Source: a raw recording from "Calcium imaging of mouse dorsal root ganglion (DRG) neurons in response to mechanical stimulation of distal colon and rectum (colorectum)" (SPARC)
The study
The authors image dorsal root ganglia (DRG) still connected to the colorectum ex vivo, apply mechanical and chemical stimuli to the gut, and map which sensory neurons respond and where they lie.

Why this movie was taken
It is one of many recordings, collected to characterise colorectal neurons ganglion by ganglion; it was not chosen for what it shows and may be uneventful. It films the T12 DRG of a male mouse (9.4 weeks, saline group) in widefield. VGLUT2 sensory neurons express the calcium sensor GCaMP6f (brighter when calcium rises); only a small share serve the colon. The stimulus, read from the file name, is probably graded distension (steps from 15 to 60 mmHg); onset times are not recorded. Top: fluorescence as deposited, reduced in size. Bottom: same field, aligned, showing each spot's rise over its baseline relative to its surroundings (black none, white 4%), lightly smoothed. It hides field-wide changes; focus shifts, movement or debris can light it up, and rings or crescents are probably dust. 175 frames, one in 12 of 2100 kept, so brief events may be missed. No time stamps (complete recordings last about 30 to 35 s) or scale.

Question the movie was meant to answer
Do any neurons in this ganglion change their calcium signal during the stimulus, and if so which, when and how?

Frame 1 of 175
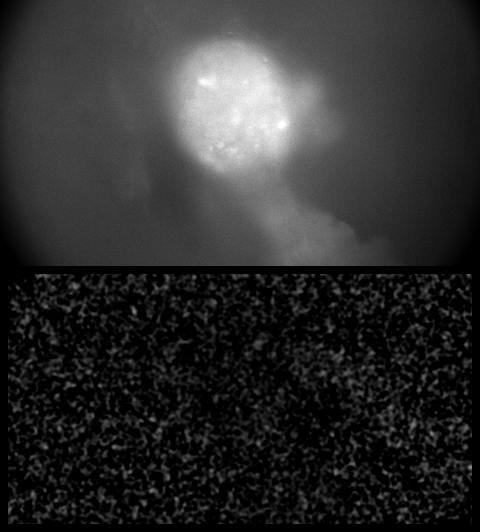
The rounded body is the T12 dorsal root ganglion, packed with the cell bodies of sensory neurons; the dimmer strand leaving one pole is probably its nerve or root, carrying their axons. Each neuron sends one branch to the periphery and one to the spinal cord. In mice, splanchnic afferents of the colorectum have their somata at about T10 to L1 (PMC12401814), but tracing from the distal colon labels only scattered neurons at T10-12 and most at L6 (PMC11263295). Few cells here are therefore likely to be colorectal; most serve skin, muscle and other viscera.

Distension should stretch the endings in the gut wall and open mechanically gated channels. If the resulting spikes invade the soma, voltage-gated calcium channels open and GCaMP6f brightens. Graded pressure steps can thus separate low- from high-threshold afferents, and sustained from adapting ones.

For now the ganglion appears quiet. A few somata, or small groups of them, stand out against the diffuse glow of out-of-focus neighbours, but one frame cannot say whether they hold more sensor, have higher resting calcium or simply lie nearer the focal plane. None shows a clear rise: one faint soma-sized spot on the side facing the flanking tissue barely exceeds the grain, and a weak haze lies over that tissue. Whether any pressure is already applied is unknown.

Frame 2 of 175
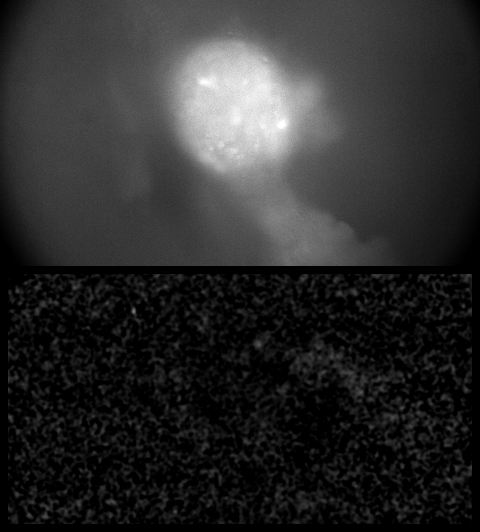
The ganglion's neurons still show no convincing calcium response. The soma-sized spot on the side facing the flanking tissue stands slightly above its surroundings, but no more than in the previous frame and far below the 4% ceiling. It is at most a candidate: a neuron that began the recording with slightly raised calcium, or a cell in slightly different focus.

The broader signal lies outside the main body, as a weak, diffuse haze over the blurred tissue along the ganglion's flank. It too is as strong as in the previous frame, so it is a starting offset and not a response to anything that has just happened. Stretch-driven spiking in a few colonic afferents should light up separate cell bodies, whereas this haze follows the tissue as a whole; a slow drift in focus or background brightness explains it better than neuronal calcium. Roughly 0.2 s separates these frames, long enough for GCaMP6f to begin reporting a burst of spikes, but no soma has clearly switched on.

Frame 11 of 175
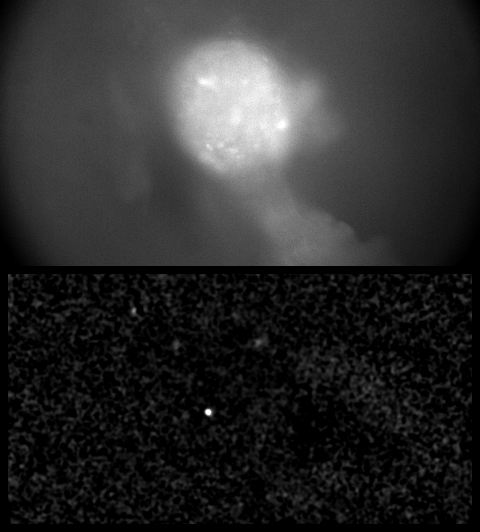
One neuron now gives the first convincing calcium response. It belongs to the cluster of small bright somata near the ganglion's nerve-strand end, where a single compact spot emerges at frames 5 to 7 and reaches the 4% ceiling by frames 9 to 11. In the raw fluorescence the same cell climbs to about 12% against its surroundings, well past that ceiling. Its neighbours change by no more than about 1%, which rules out a shift or refocus of the whole cluster.

The climb lasts roughly 1 s without falling back. In the same kind of preparation of lumbosacral ganglia, one spike gives a rise of just over 3% and the signal clears within 1 to 2 s (PMC6513768). The soma is therefore probably accumulating calcium from repeated spikes, with each opening voltage-gated channels faster than pumps clear the ion. A colonic afferent driven by distension would fit, but without an onset time spontaneous firing remains possible.

The earlier candidate soma persists weakly, and a faint spot at the opposite edge is equally uncertain. The flank haze has not sharpened into cells.

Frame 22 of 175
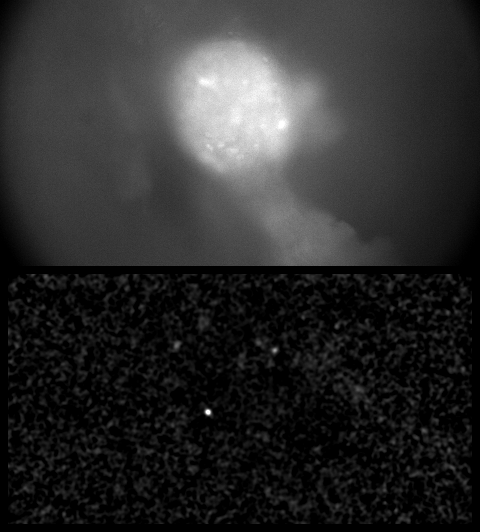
The first neuron holds its calcium high but not steady, while a second, weaker candidate is recruited near the ganglion's margin facing the flanking tissue. The first soma stays at the 4% ceiling for about 2 s, yet beneath that ceiling the raw fluorescence peaks near 13% at frames 11 to 15, sags to about 9% by frames 18 to 20 and then starts to climb again. Firing probably slackened and picked up, so this is closer to two overlapping bursts than to a flat plateau. Adaptation to a held stretch followed by a stronger one would fit, as would irregular spontaneous firing.

The new spot lies beside the earlier candidate soma. It emerges at about frame 17 and strengthens over roughly 1 s, to about 4% in the raw fluorescence, while that neighbour stays weak and does not climb with it, which argues against a shared shift. If neuronal, its later onset could mean a higher threshold or sparser firing, but without a pressure trace that is a guess. Caution is needed, because a similar small spot outside the ganglion came and went, probably as drifting debris. The opposite-edge spot stays faint, and the flank haze remains diffuse.

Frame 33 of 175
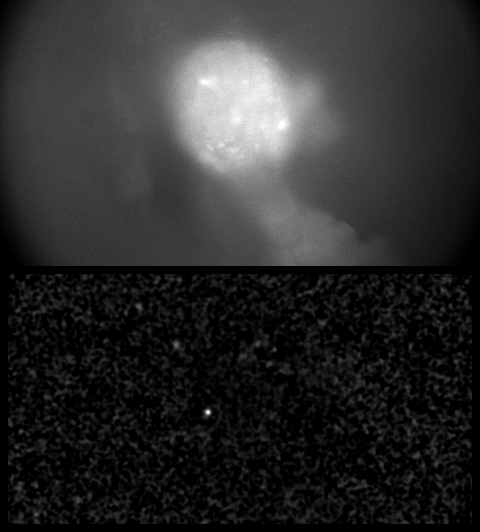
The first neuron reloads briefly and then begins to recover. Its raw fluorescence climbs back to about 11% at frames 24 to 26, then falls steadily to about 7% by frame 33, although its spot still looks near the 4% ceiling. Firing has probably slowed or stopped, so pumps and mitochondria now remove calcium faster than it enters. An afferent adapting while the gut stays stretched would do this; the end of a stretch, or of spontaneous firing, could do the same.

The second candidate did not become a sustained responder. It weakens from about frame 24 and is almost lost in the grain by frame 33, so its rise took about a second and its fall about two. A short burst would fit, and the ganglion moved far too little to produce it, but the spot is small and sits where the ganglion's surface is uneven, so it stays a candidate.

No new soma clearly joins. The opposite-edge spot stays faint, while the flank haze wavers and thins without resolving into cells.

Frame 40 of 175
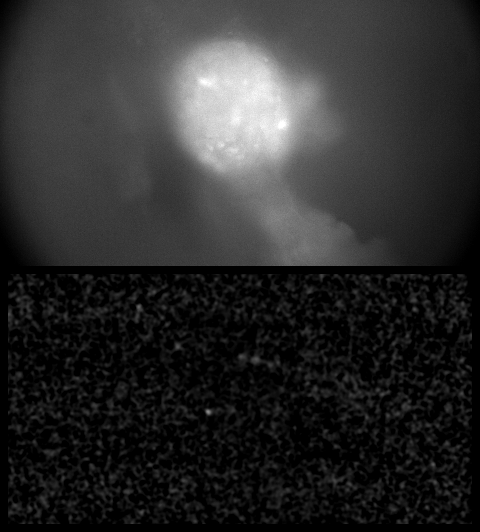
The first neuron continues a slow recovery. Its raw signal falls from about 7% at frame 33 to 4% by frame 40, on a smooth decay that began near frame 26 and has a time constant of about 2.5 s; only now does its spot drop clearly below the 4% ceiling. In lumbosacral ganglia the signal clears within 1 to 2 s after a spike (PMC6513768), so this longer tail probably reflects a large calcium load, or a few trailing spikes, while extrusion and mitochondrial uptake outpace entry. Adaptation, the end of a stretch or the end of spontaneous firing would look alike.

Two weak, adjacent spots appear deeper inside the ganglion at about frame 37 and last to frame 40. They could be weakly active neurons, but they emerge together and reach only about 2%, when another patch near the nerve-strand end appears for a single sampled frame, so they are not separable from background change. A small sideways shift of the tissue around frame 31 was already reversing, and is too small to account for the first neuron's fall. The opposite-edge spot fades, and the flank haze stays diffuse.

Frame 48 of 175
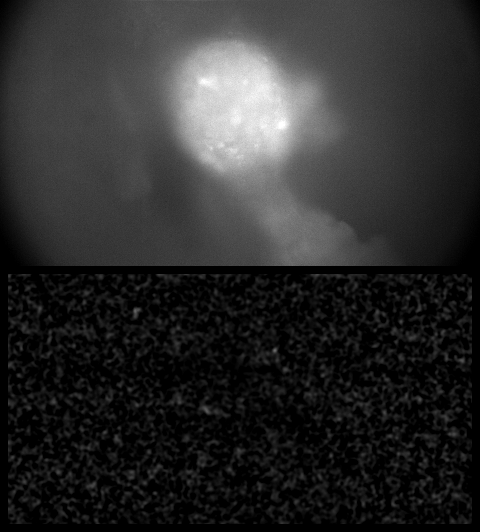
The first neuron is still returning slowly to its resting calcium. Its compact spot shrinks into a weak smear by frames 44 to 48, but in the raw fluorescence the soma keeps about 3% at frame 44 and 2% at frame 48, so the decay is simply continuing, with no sudden end. With little new entry, pumps and mitochondria have cleared most of the calcium about 8 s after it first rose. The whole fall follows one smooth curve while neighbouring somata stay flat, so focus explains little of it.

The two deeper spots fade together by about frame 43, which still favours a shared change over two independently firing neurons. A tiny point appears near the flank-facing margin at frames 47 to 48, at the place where the second candidate brightened at frames 17 to 33. That return makes one small source there more likely than chance grain, but it is still too brief to call a response. No other neuron convincingly joins, and the flank haze only flickers. If distension is continuing, it is recruiting no further clear responder here.

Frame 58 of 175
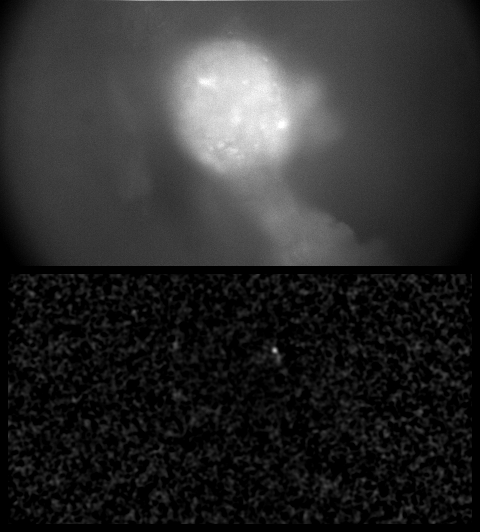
The candidate neuron on the flank-facing margin is probably raising its calcium again as the first neuron finishes recovering. The tiny point at the place that brightened at frames 17 to 33 persists and strengthens over about 2 s, to between 4 and 5% in the raw fluorescence, slightly above its earlier episode. At first it is a blurred patch. By frame 53 it has a tail pointing along the margin, and by frame 58 a compact head dominates while the tail fades. Head and tail could be two adjacent cells, or one soma and its process, with different calcium time courses. A gradual build-up fits low-rate firing, but whether a second stretch drove it is a guess.

The tissue at this margin moves far too little to mimic the rise. The spot is nevertheless small, lies among fine surface detail and shows no obvious new bright soma in the raw fluorescence, so it remains less certain than the first responder. That first neuron reaches the grain at about frame 58 without reactivating, suggesting it has stopped firing. Faint opposite-edge patches waver without growing.

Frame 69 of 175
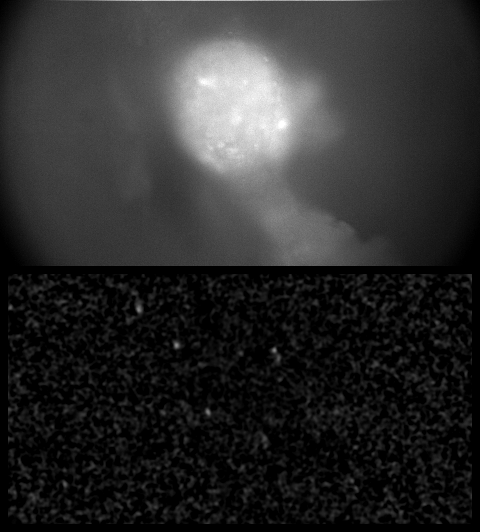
The first neuron is firing again, weakly. A compact spot is faint in the soma cluster at frame 65 and distinct by frames 67 to 69, at exactly the place of the first response, and the same soma climbs to about 3% in the raw fluorescence while its neighbours stay flat. It is a reactivation at about a quarter of the first peak, so fewer or slower spikes are probably reaching the soma. A weaker drive, an adapted ending or a sparse spontaneous burst would all fit.

The margin candidate is no longer building calcium. Its spot peaks around frames 58 to 60 and then falls to little more than half over about 2 s, while head and tail become nearly equal; slower discharge that lets clearance catch up would do this.

The opposite-edge spot, previously wavering, becomes compact by about frame 60, peaks near frame 66 and persists to frame 69. It is broader than the first neuron's spot, as a deeper, blurred cell would be. The ganglion's rim has hardly moved, so its persistence makes it a more credible weak responder. A similarly bright spot appears outside the ganglion at frame 69, probably debris, so brightness alone cannot establish firing.

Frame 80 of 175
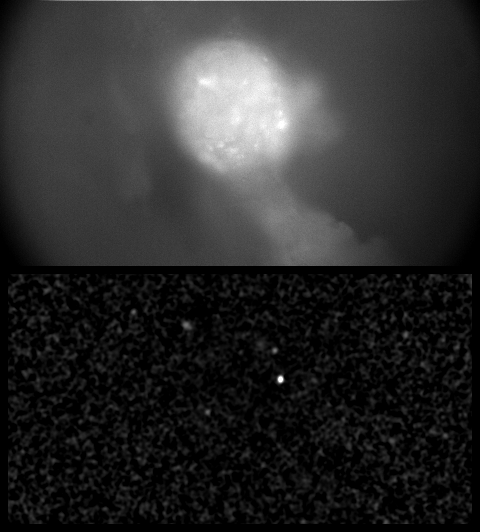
A neuron on the flank-facing side has switched on, giving the clearest calcium response since the first responder. Its compact spot is faint at frame 71, distinct at 73 and at the 4% ceiling by 75. A small soma also becomes visible at this site in the raw fluorescence, while the brighter cell beside it stays flat, so a shared shift is excluded. Under the ceiling the rise continues: a slow start of 1 to 2% from about frame 67, then a steep climb to about 9% by frames 78 to 81. Repeated spikes are probably loading the soma with calcium, sparsely at first and then faster. The later start could mean a higher distension threshold, or spontaneous firing.

The first neuron's weak reactivation overlaps this onset. It tops out near 4% at frames 73 to 76, about a third of its first peak, and then declines. The margin candidate's tail fades, leaving a weak head. The opposite-edge spot fades from about frame 73, and a different patch appears farther along that rim at frame 78. Two sites trading places along a rim that has not measurably moved could be two weakly active, blurred cells, but neither is sharp enough to confirm.

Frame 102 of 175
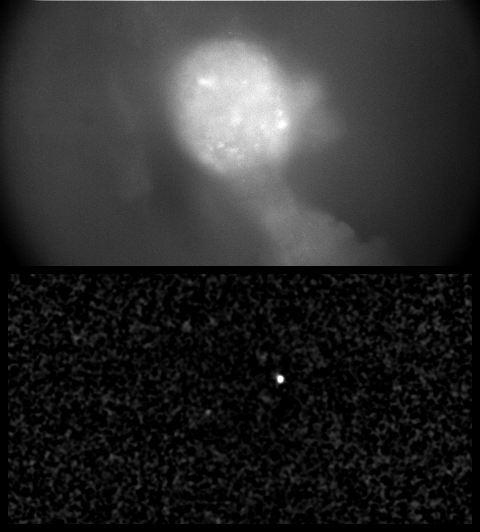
The flank-facing neuron is still building calcium, now about 5 s after it reached the 4% ceiling. Under that ceiling its raw signal creeps from about 9% at frame 80 to a peak near 11% at frames 97 to 101, while the brighter soma beside it stays flat. This cell is probably firing steadily, so that entry slightly exceeds removal by pumps and mitochondria. A slowly adapting stretch afferent would fit, but ongoing spontaneous firing would too.

The first neuron fires a third time. Its spot, nearly lost at frame 84, returns at 87 and peaks around 91 to 94 at nearly 7%, about half of its first response, then decays to about 3% by 102 with a time constant of roughly 2 s. The place is the same to within a fraction of the soma and the neighbours do not change, so this is renewed firing and not movement. A short burst explains the quick rise and slower fall.

The margin candidate is gone by about frame 88. The patch on the opposite rim strengthens, peaks at about frame 91 near 4% and fades by about 102; it is broad, as a deep, blurred cell would be, and remains ambiguous.

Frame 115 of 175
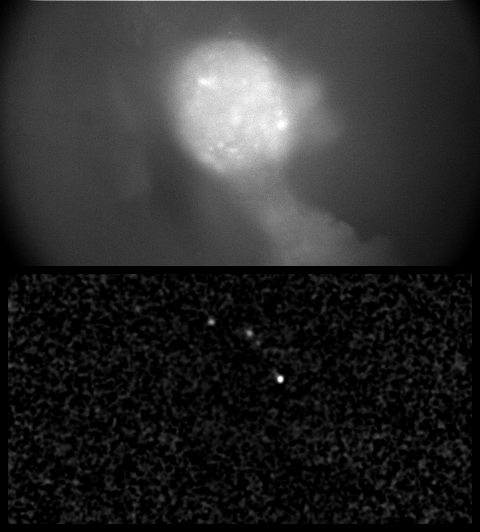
The flank-facing neuron is still active about 8 s after it switched on, but its calcium has begun to sag. The spot looks unchanged at the 4% ceiling, yet the raw signal has slipped from about 11% near frame 100 to about 9% by frame 115. Firing probably continues at a slightly lower rate, as in an afferent that adapts slowly; weaker stretch or irregular spontaneous firing would look the same.

Two weak spots emerge in the half of the ganglion away from the nerve strand. The outer one builds from about frame 97 and is clear by 104; the inner one follows, growing from about 102 to 112. Both reach 3 to 4% in the raw fluorescence, while bright somata elsewhere hold steady in position and sharpness, so low-rate firing in two neurons explains them better than a shift. A third spot appears beside the inner one by frame 111, then dims; it lies where the earliest candidate soma stood at the start. At frame 109 a faint streak runs from the inner spot toward the sustained responder; it could be an axon, but it is too brief to call.

The first neuron's third episode decays into the grain by about frame 112.

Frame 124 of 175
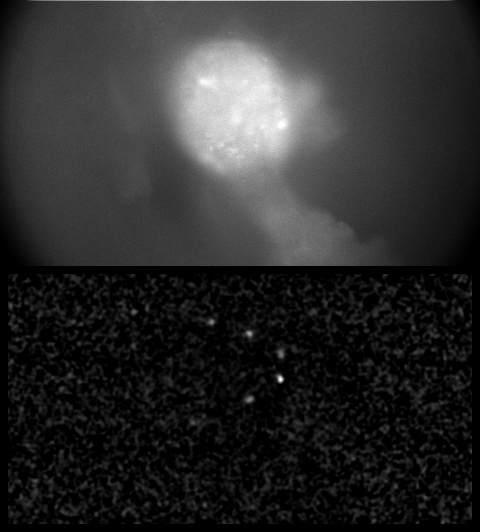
The flank-facing neuron is recovering in earnest about 9 to 10 s after it switched on. Its spot shrinks from about frame 119 and the small soma stands out less: the raw signal falls from about 9% at frame 115 to 5 to 6% at 120 to 124, roughly half of its peak. Slower firing would let pumps and mitochondria remove calcium faster than it enters. Adaptation would fit, as would the end of a stretch. The brighter soma beside it stays flat, so focus is not the cause.

The two weak spots from about frame 104 have now lasted nearly 4 s and begin to diverge: the outer one dims while the inner holds. That strengthens the case for separate, low-rate firing.

Two other sites brighten around frame 117. One is the flank-facing margin, where the head and tail seen at frames 48 to 69 light up again and the tail is left by frame 123. The other, nearer the nerve-strand end, halves at frame 121 and returns by 123 to 124. That is fast, but GCaMP6f can follow two short bursts, and no matching movement is seen; its blurred outline leaves it unconfirmed.

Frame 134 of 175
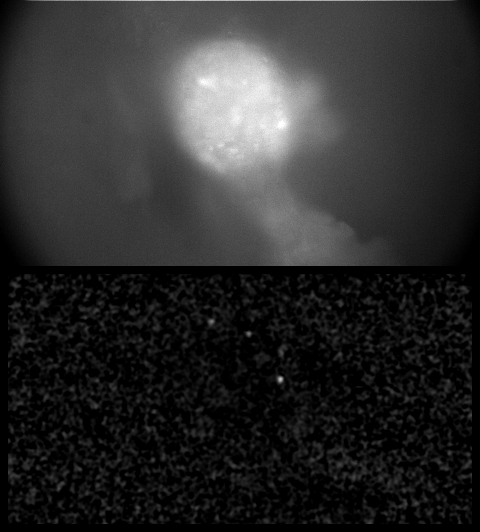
The flank-facing neuron keeps recovering slowly, about 11 to 12 s after it switched on. Its spot stays compact but dims step by step, and the raw signal drifts from about 6% at frame 124 to between 4 and 5% by 134, well under half of its peak. Calcium removal only slightly outpaces entry. The decline is about three times slower than the first responder's, which suggests that some firing continues, because two somata with similar sensors should otherwise clear calcium at more similar rates.

The weaker candidates are subsiding too. The one nearer the nerve-strand end fades from frame 124 and is lost by 129 to 130. The tail on the flank-facing margin loosens and roughly halves by 134. Of the two spots from frame 104, the inner now dims while the outer recovers to about frame 131 before fading; this reversal fits separate low-rate firing. No new soma joins, so any continuing distension recruits no further clear responder.

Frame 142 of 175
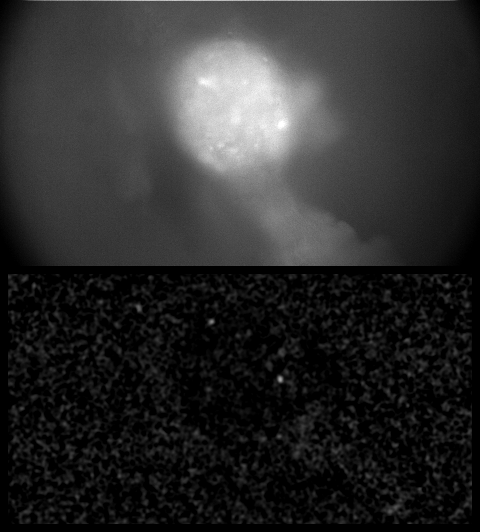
The flank-facing neuron is still holding raised calcium about 13 s after it switched on. Its raw signal stays between 4 and 5% through frame 140 and is about 4% by 142; the small brightening of its spot around frames 137 to 139 is within the noise. Calcium is therefore close to a low plateau, as expected if low-rate firing nearly balances removal by pumps and mitochondria. Image sharpness dips slightly over this interval, but too little to create or hide a signal of this size.

The patch on the flank-facing margin strengthens slightly at frames 137 to 139, then loosens within about 0.5 s, too small a change to interpret. Of the two spots from frame 104, the inner fades and is nearly lost by 142, while the outer persists and remains a possible low-rate responder. A diffuse haze strengthens beside the base of the nerve strand without resolving into cells, which, with the lower sharpness, suggests a slight focus drift. No new neuron convincingly joins.

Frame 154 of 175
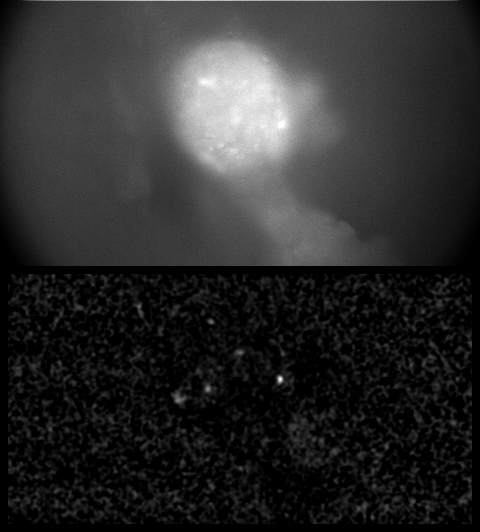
The flank-facing neuron remains active about 15 s after it switched on, although its calcium signal now fluctuates. Its spot holds through frame 146, weakens around 148 to 152, then returns near the 4% ceiling by 154. A renewed burst of spikes could reload a soma that had partly cleared its calcium, so this cell has not settled back to rest. Focus could contribute, because the soma cluster near the nerve-strand end changes outline over the same interval.

Two sites on the opposite side of the ganglion emerge together at frame 148 and strengthen over about 1 s. The inner one becomes compact, as a newly firing neuron would, while the one on the rim stays broad and irregular, which suits edge movement better. A faint mid-ganglion patch joins by 154. Higher pressure could recruit cells together, but a shared shift is at least as likely.

The outer spot from frame 104 fades gradually without vanishing. The haze beside the nerve-strand base stays diffuse.

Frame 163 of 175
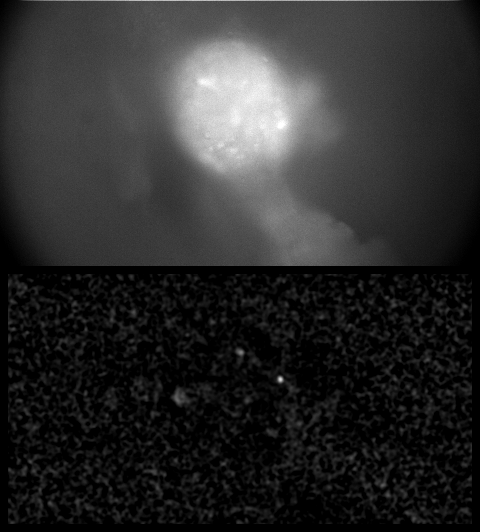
The flank-facing neuron is probably clearing calcium again, about 17 s after it switched on. Its spot stays at the ceiling to about frame 159, then shrinks and dims modestly by 163 without nearing the grain. If the return at frame 154 was a renewed burst, it has probably slowed, and pumps and mitochondria are catching up. This cell has recovered from similar dips before, so this one need not be final.

Of the two opposite-side sites that appeared together, the inner fades into the grain by about frame 161 while the broad rim patch persists. A brief burst in the inner cell would fit, but its weak signal leaves movement possible. The mid-ganglion patch becomes compact by frame 157 and is still present at 163, which makes it a somewhat better candidate for a weakly firing neuron. A neighbouring speck lasts only a few frames.

The outer spot from frame 104 is lost by about frame 157. The haze by the nerve strand changes shape and thins without forming cells, again favouring movement or focus.

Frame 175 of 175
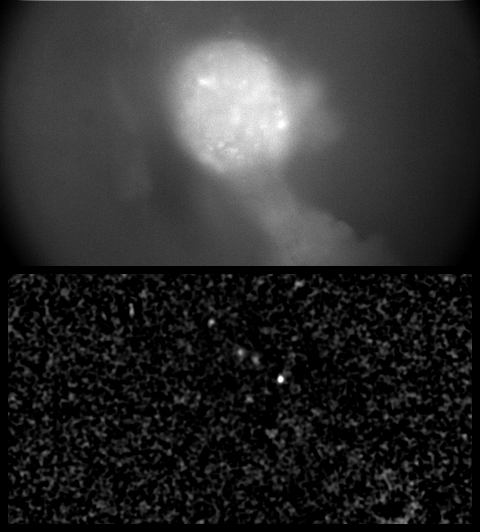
The flank-facing neuron reloads with calcium and ends the recording still active, about 19 s after it switched on. Its raw signal is near 4 to 5% at frames 163 to 166, climbs to about 8% by 168 and is near 9% at the end, most of its earlier peak, while the brighter soma beside it stays flat. Renewed spiking has driven calcium entry past removal again, so the earlier decline did not exhaust the cell.

The mid-ganglion patch strengthens to about 4% and persists, a plausible weak responder. A compact spot emerges around frame 167 in the half away from the nerve strand, exactly where the outer site stood from frame 104, so that cell is probably firing again. The flickering site nearer the nerve-strand end also returns. A neighbour of the mid-ganglion patch appears only at 173, and stronger grain in the last frame makes it uncertain. The opposite-rim patch fades.

Overall, two neurons respond convincingly: one early, over about 8 to 10 s, then twice more and weaker; the other late and persistently, with two reloads. The outer, inner and mid-ganglion sites are probable weaker responders. Without a pressure trace, none can be tied to distension.

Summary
The T12 ganglion holds sensory cell bodies whose peripheral branches serve gut, skin, muscle and other tissues. When spikes invade a soma, voltage-gated channels admit calcium, GCaMP6f brightens, and pumps and mitochondria then clear it. Times assume a little under 0.2 s per shown frame.

Most neurons stayed quiet, and two responded convincingly. A small soma in the cluster near the nerve strand rose from frame 5, peaked near 13% at about 2 s, sagged, reloaded at frames 24 to 26 and decayed with a time constant of about 2.5 s, back to rest at about frame 58. It fired twice more, to about 4% (frames 65 to 84) and 7% (87 to 110). A second soma, on the flank-facing side, switched on at about 13 s (frames 67 to 71), reached 9% by frame 80 and 11% at about frame 100, declined slowly to 3% by 150, then reloaded twice and ended near 9%. Both probably fired repeatedly, since single spikes in this kind of preparation give just over 3% and clear in 1 to 2 s (PMC6513768). A few weaker sites reached about 4%.

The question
Yes: two neurons clearly change their calcium signal, one early and in three diminished episodes, the other late and persistently. Neighbouring bright somata vary by about 1% and the ganglion moves by no more than about 0.3 of an image pixel, so neither response is movement or focus. Three weak sites inside the ganglion (outer, from frame 104 and again from 167; inner, 104 to 135; mid-ganglion, from 154) also exceed what movement or focus predicts and are probable low-rate or out-of-focus neurons. Sites on the rims and the flank-facing margin are unconfirmed.

The movie cannot show that distension caused any of this. It has no pressure trace, so thresholds and adaptation cannot be assigned, and nothing identifies these cells as colonic; distal-colon neurons are scattered at T10-12 (PMC11263295).

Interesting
1. The first responder fires three times at the same spot, each later episode weaker than the first, and is silent after about frame 112 while the second keeps going. If pressure rose in steps, an afferent should not fall silent at the highest ones, so spontaneous or non-colonic firing is a real alternative. High confidence in the events, low in the cause. Test: repeat timed pressure steps with varied rest intervals.

2. The two neurons do not respond alike in other recordings of this field, probably also of distension. In one the first soma is active late and long while the second is silent and a neighbouring cell responds; in another neither responds. Either the stimuli differ or the firing is not locked to them. Moderate confidence. Test: record gut pressure with the images and compare trials with sham trials.

3. The outer site recurs within this movie and lights up in another recording of the field, at a different time. Recurrence suggests a real low-rate neuron, though a surface speck is not excluded. Moderate to low confidence. Test: electrical stimulation of the colonic nerve, plus retrograde labelling from the colon.

